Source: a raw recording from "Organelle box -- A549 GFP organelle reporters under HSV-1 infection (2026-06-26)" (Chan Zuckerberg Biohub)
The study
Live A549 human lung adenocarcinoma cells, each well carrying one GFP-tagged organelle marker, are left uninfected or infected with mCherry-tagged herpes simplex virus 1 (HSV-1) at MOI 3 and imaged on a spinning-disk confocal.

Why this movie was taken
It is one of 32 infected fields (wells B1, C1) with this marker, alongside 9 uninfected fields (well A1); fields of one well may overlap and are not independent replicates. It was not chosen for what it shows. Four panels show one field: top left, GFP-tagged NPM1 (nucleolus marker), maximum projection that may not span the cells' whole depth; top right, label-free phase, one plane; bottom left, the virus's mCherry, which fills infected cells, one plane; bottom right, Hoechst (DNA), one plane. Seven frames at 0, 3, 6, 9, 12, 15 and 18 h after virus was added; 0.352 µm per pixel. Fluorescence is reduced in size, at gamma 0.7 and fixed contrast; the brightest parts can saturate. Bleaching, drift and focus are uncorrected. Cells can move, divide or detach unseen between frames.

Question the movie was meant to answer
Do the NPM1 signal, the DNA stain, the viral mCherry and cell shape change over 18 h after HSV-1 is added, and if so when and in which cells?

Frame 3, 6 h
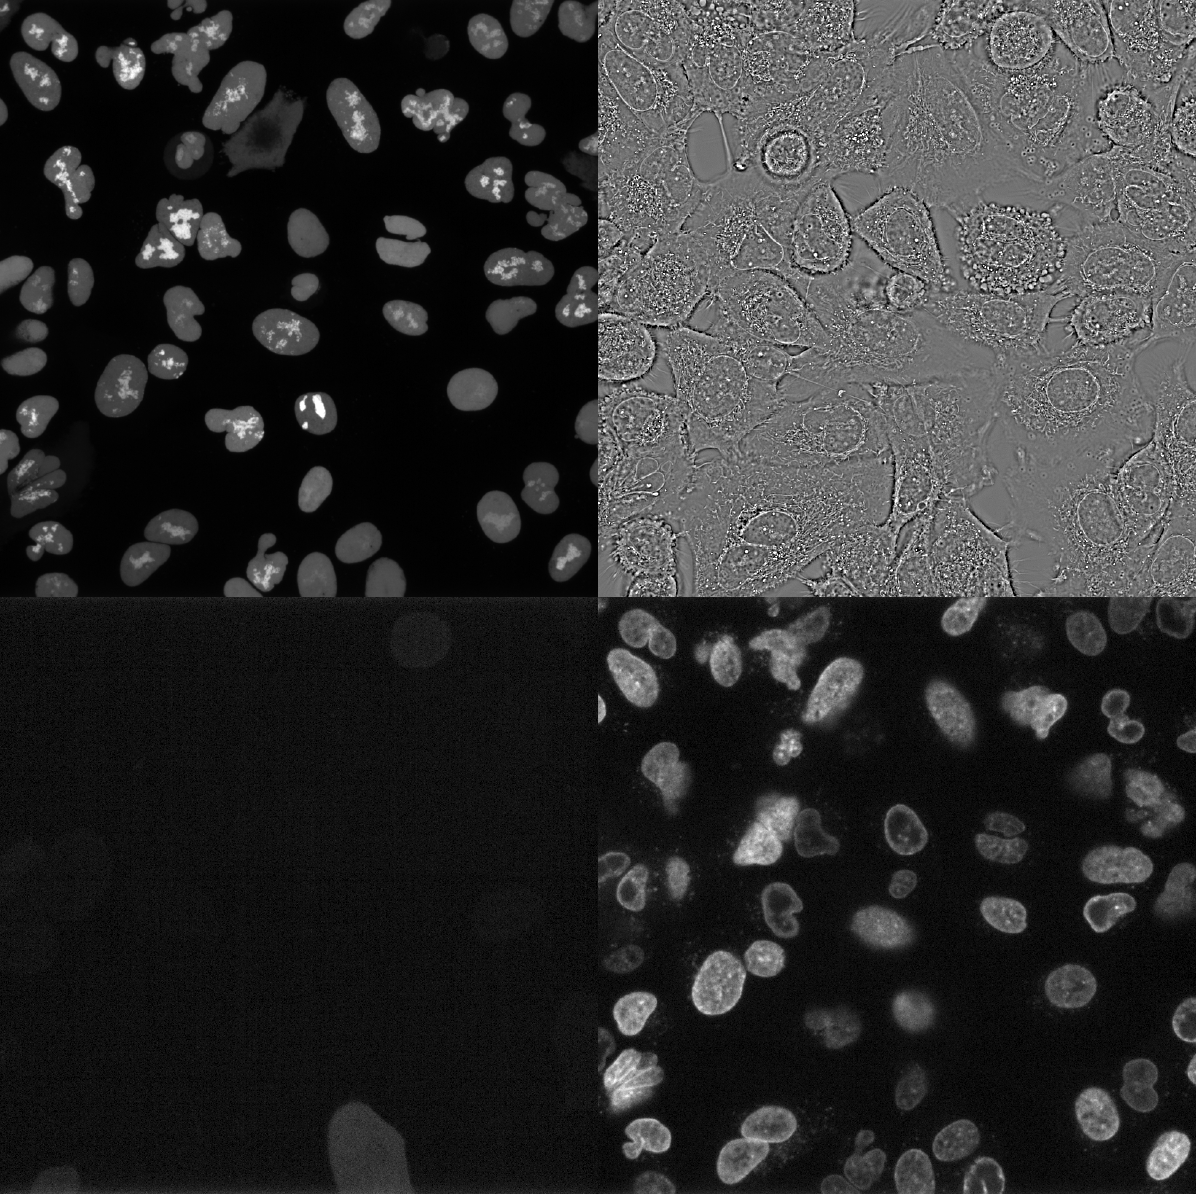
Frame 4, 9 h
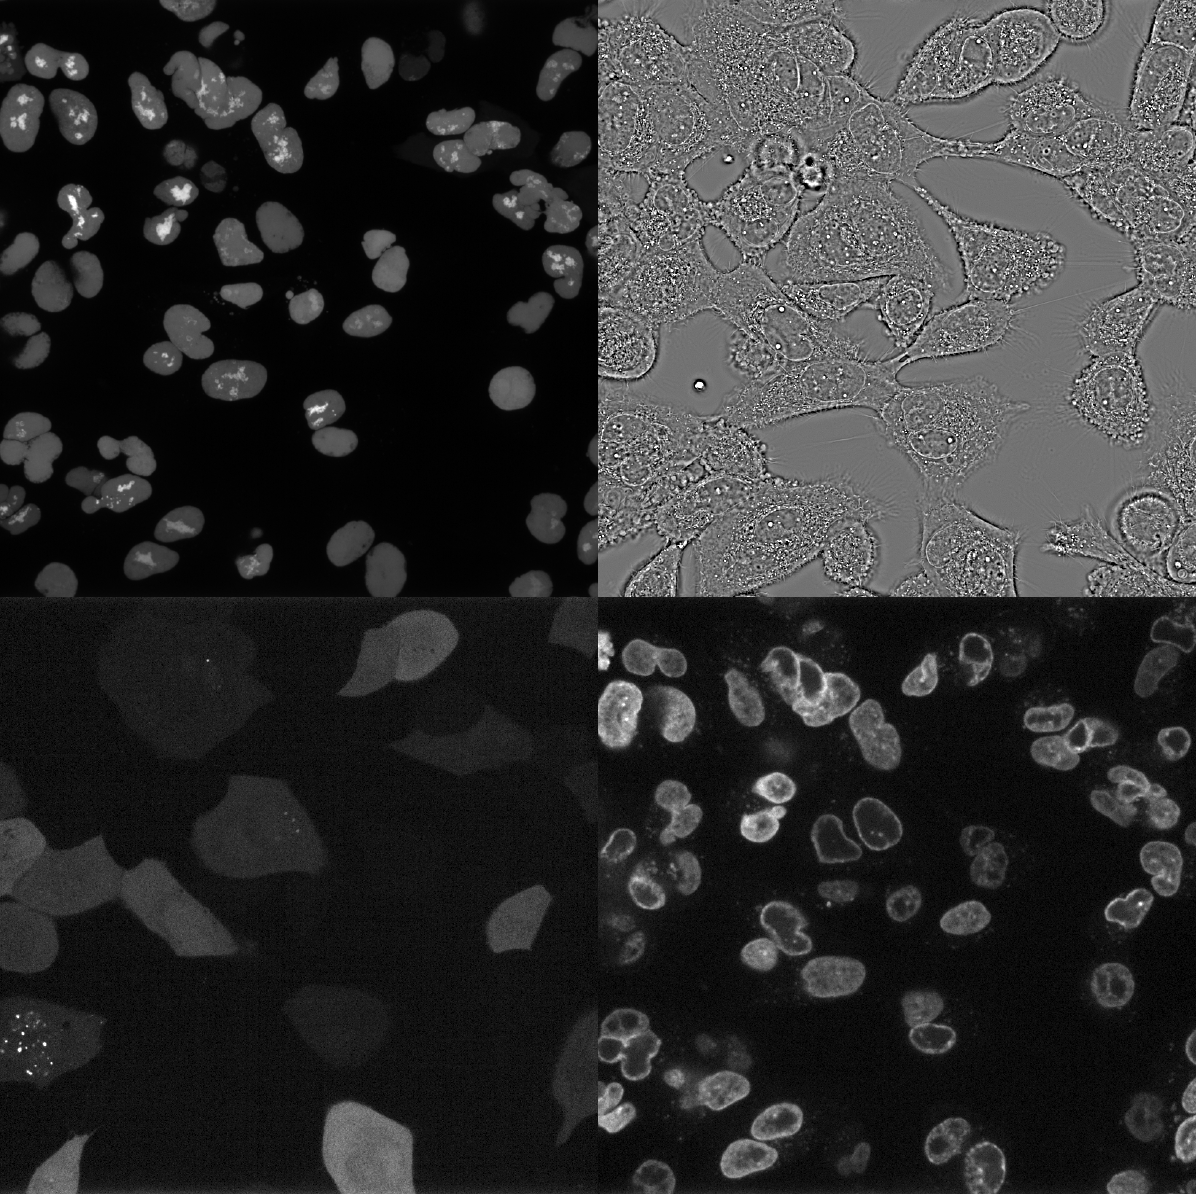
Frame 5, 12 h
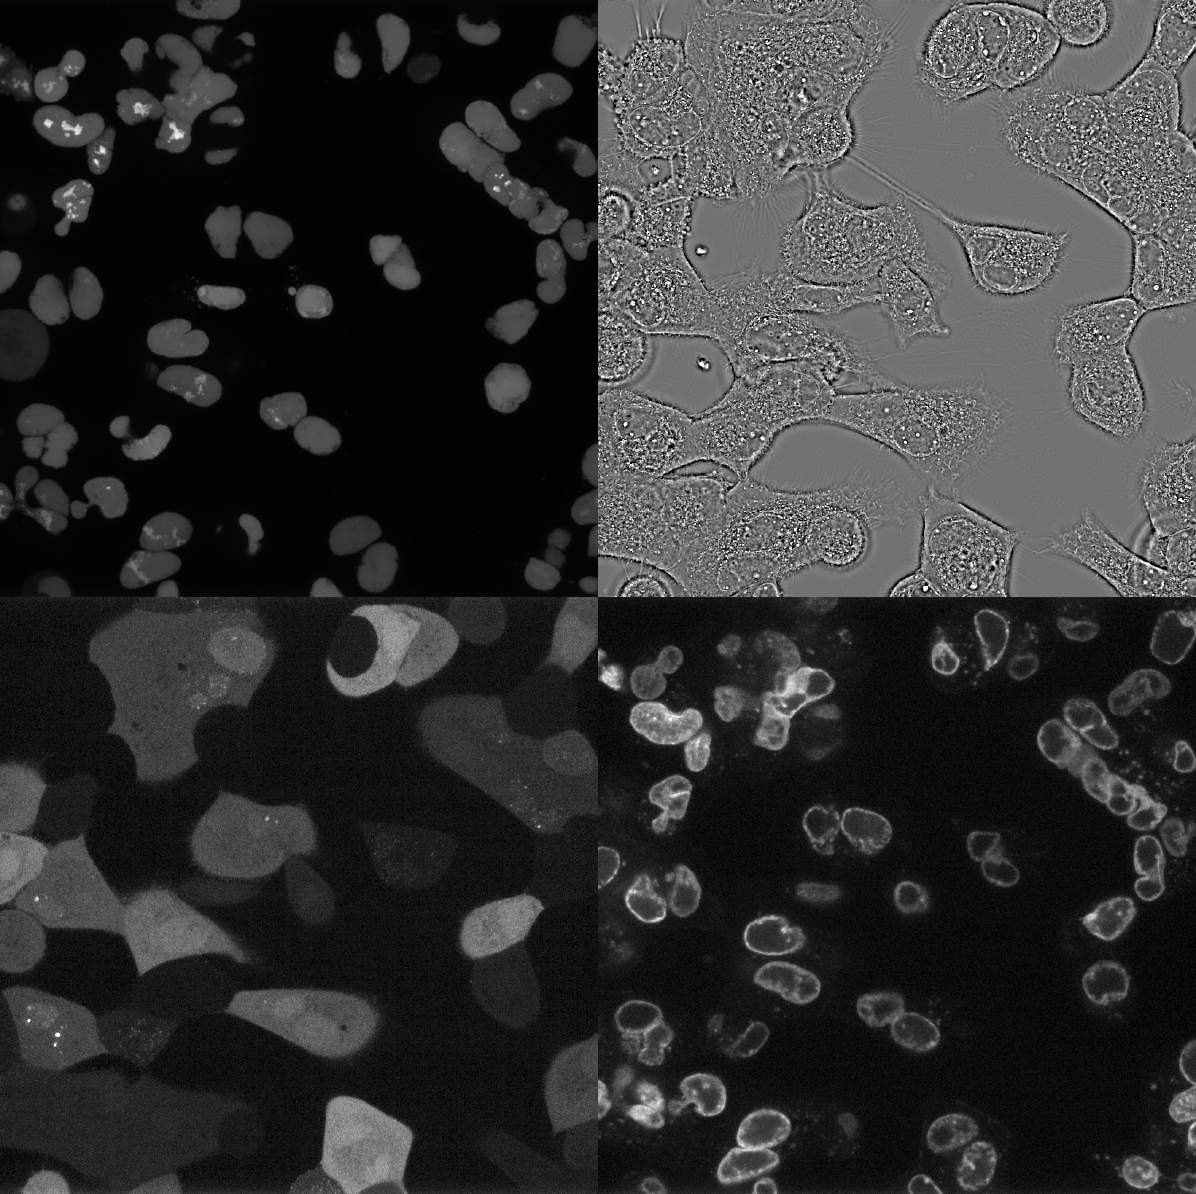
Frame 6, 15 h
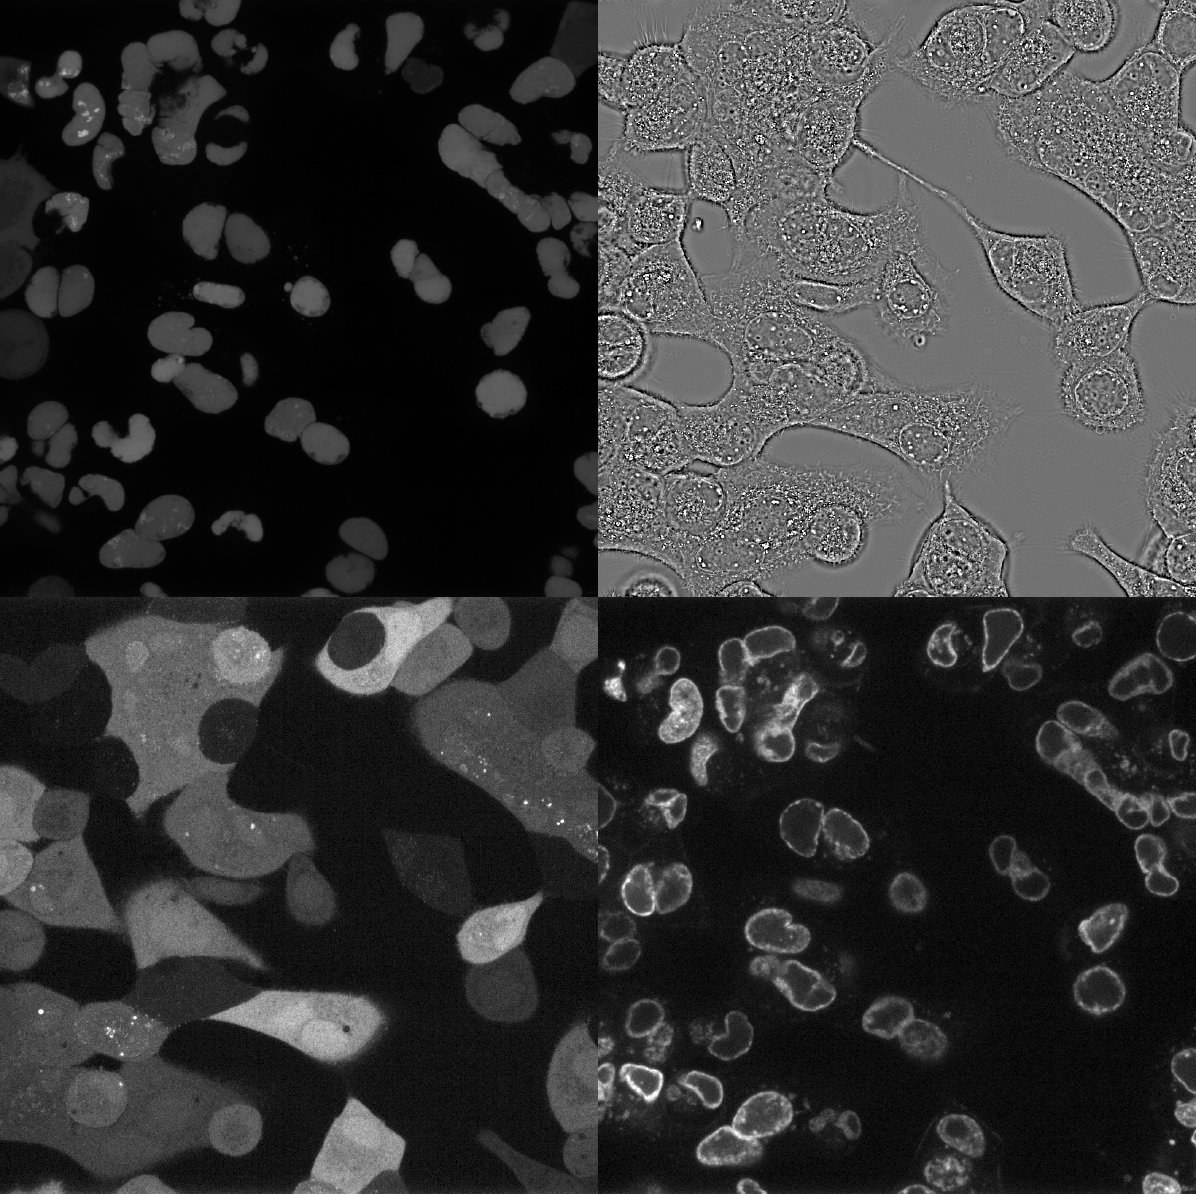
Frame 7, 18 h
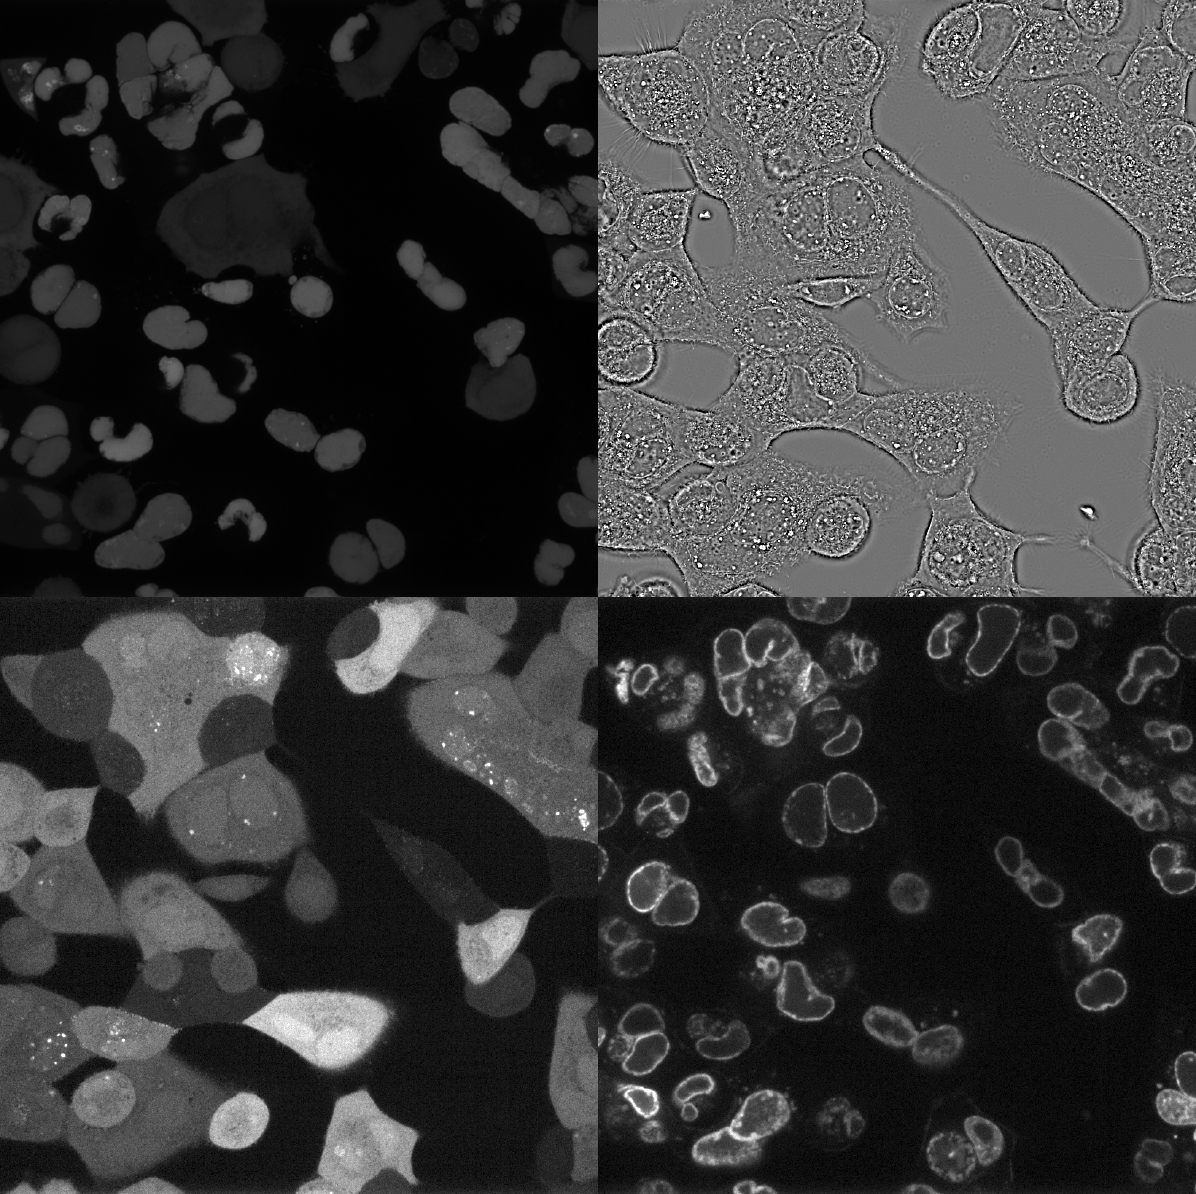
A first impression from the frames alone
NPM1 escape looks all-or-none per cytoplasm: both nuclei of one cell lose it in the same interval, both nuclei of another keep it. Seen: at 15 h both nuclei of the upper pair retain NPM1; at 18 h NPM1 fills the whole cell dimly and neither nucleus stands out strongly. The lower pair keeps NPM1 in both nuclei despite bright mCherry. Inference: if one nucleus ruptured at random, its intact neighbour should go on importing NPM1 and stay bright. Paired loss points to a shared trigger such as loss of nuclear import, energy failure, kinase activation or plasma-membrane damage, rather than independent tears. This separates transport failure from rupture better than the leak alone. It rests on few cells and 3 h gaps.

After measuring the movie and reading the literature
Two nuclei in one infected cell leak together
In 1 of 26 herpes-infected cells with several nuclei, both nuclei spilled a nucleolar protein into the shared cell body within the same three hours, but a second cell may have lost it from its nuclei one after the other, so no all-or-none rule is shown.

One clear cell, not a rule, supports this finding. Among 26 hand-picked infected cells with several nuclei, 66 nuclei in four fields, only the upper pair emptied clearly from both nuclei between 15 and 18 h. The tests needed to identify a shared trigger, minute-scale timing with a nuclear tracer and an import reporter, cannot be run here. One other cell may speak against it.

What is seen is solid. The upper pair falls from 167 and 132 to 44 and 46 units while cytoplasm rises from 2 to 29; the lower pair keeps 0.96 and 0.92 of its signal with no measurable cytoplasmic rise. Both Hoechst rings stay sharp and GFP is unsaturated. Maximum projection could dim a nucleus that left the imaged depth, but would not fill the cytoplasm. mCherry is retained, so gross lysis is unlikely. The retaining pair has more mCherry, so reporter level alone does not predict release.

The upper nuclei lie in two cells at 6 h and in one outline at 9 h, when their NPM1 patterns still differ. Fusion is the likely origin, and makes joint release more interesting than in sister nuclei.

The contrary evidence is the lower-left cell M11. One nucleus falls from 108 to 65 between 12 and 15 h; the other holds until 15 h, then falls from 126 to 62. That would be staggered loss, the refuting pattern. Crowding and blur make the tracking uncertain, and projection or focus could produce the first dimming. Partial release also occurs in single-nucleus cells, and some retaining syncytia change unequally. 'All-or-none' is therefore not established.

Several bright-dim partners were unequal by 6-9 h and look inherited. One dim nucleus in O5 could not be timed. A crude rate, about 13 newly released nuclei against 186 retaining ones, implies about 4% double losses under independence; one case cannot test that.

Even genuine synchrony would not distinguish import failure from envelope opening, since a viral factor in the common cytoplasm could open both nuclei. The nearest opened paper, PMC6584977, shows pore dilation and envelope impairment late in HSV-1 infection by electron microscopy. Live rupture work shows re-import with a 54 min average half-time, so one-sided events could be missed. The dataset has no paper. What remains new is a single live example of paired release in a probably fused cell. Widespread release is seen in infected fields; two controls show mainly mitotic filling, with one filled cell unclassified.

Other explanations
1. Independent loss of both nuclei within one 3 h window. For: one case, coarse sampling, possible staggered loss in M11. Against: an estimated 4% double-loss share under equal independent risk, from a crude rate. About 20%.
2. One nucleus opens first and triggers or precedes the other by minutes to hours. Not excluded by any measurement; M11 is compatible. About 25%.
3. Gross plasma-membrane lysis. Against: mCherry remains (nuclei 216/216 to 236/240, cytoplasm 205 to 175). An ion leak or energy failure is untested and would count as a shared cause. About 4%.
4. Mitotic envelope breakdown, which spreads NPM1 in controls. Against: two smooth Hoechst rings without condensed chromosomes at 18 h. About 3%.
5. Focus, projection, bleaching or saturation. Against: cytoplasmic rise, sharp rings, retained signal in 62 other nuclei. About 3% for the upper pair; substantial for M11.
Within a shared cause, pore dilation, envelope permeabilisation, import failure and NPM1 modification cannot be separated. Concordance does not favour transport failure over shared envelope damage.

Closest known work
Nearest: PMC6584977 (opened by passages). EM of HSV-1-infected Vero cells shows dilated nuclear pores and protruding nuclear material at 12-16 h, facilitated by Us3. Same: late HSV-1 impairment of the nuclear boundary. Differs: fixed cells, other cell line, no live nuclear-protein release; multinucleate cells not treated in the passages read. Left as new: one live fused-looking A549 cell whose two nuclei release NPM1 in one 3 h interval.
PMC3019417 (opened): UL24-linked B23/NPM1 redistribution in HSV-1 infection. Same protein and virus; differs, no release from the nucleus into the cytoplasm reported.
PMC4962089 (opened by passages): live ruptures in lamin-deficient cells, reporter recovery half-time 54 +/- 44 min. It supports the re-import logic and shows that 3 h gaps can hide transient one-sided losses. No virus.
PMC5378911 (opened by passages): channels through marginalised chromatin in HSV-1; no leak in the passages read.
PMC5962101 (not opened; abstract opening): HSV-1 cell fusion.
Searches in checks showed no report of joint nuclear release in fused HSV-1 cells; openly licensed titles and abstracts only.

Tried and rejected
Dim-beside-bright nuclei as one-sided leaks: not accepted for O1, O4, P7, Q4, unequal from 6-9 h. Omitted dim nuclei were measured later: O3's small body 91, 78, 94, 65; M12 37, 37, 35, 31; P3 66 to 58 and 71 to 86. O5's dim nucleus read 109, 239, 78, but the 15 h disc appears to lie on a bright neighbour, so its timing is unresolved; it was already a dim-looking nucleus at 9 h. Not every nucleus of the syncytia was measured, and intervals before 15 h were not scored systematically.
Second concordant cases: left-edge pair at 15 h looks like two mCherry cells; round cell near (30,350) had one C-shaped nucleus at 9 h. Neither counted.
Misplaced cytoplasm discs in a check (O3, P5, M10 and possibly P3) were retried; P5 gave no usable value, and O3 gave 1.7 to 6.1 in one disc and 0.8 to 0.8 in another. O3's nuclei (154/102 to 114/129) may exchange NPM1, but shape changed. Nuclear area was threshold-dependent and not used. The first draft's count of about 220 at-risk nuclei was by eye; segmentation gave 186, omitting dim nuclei and possibly splitting lobes.

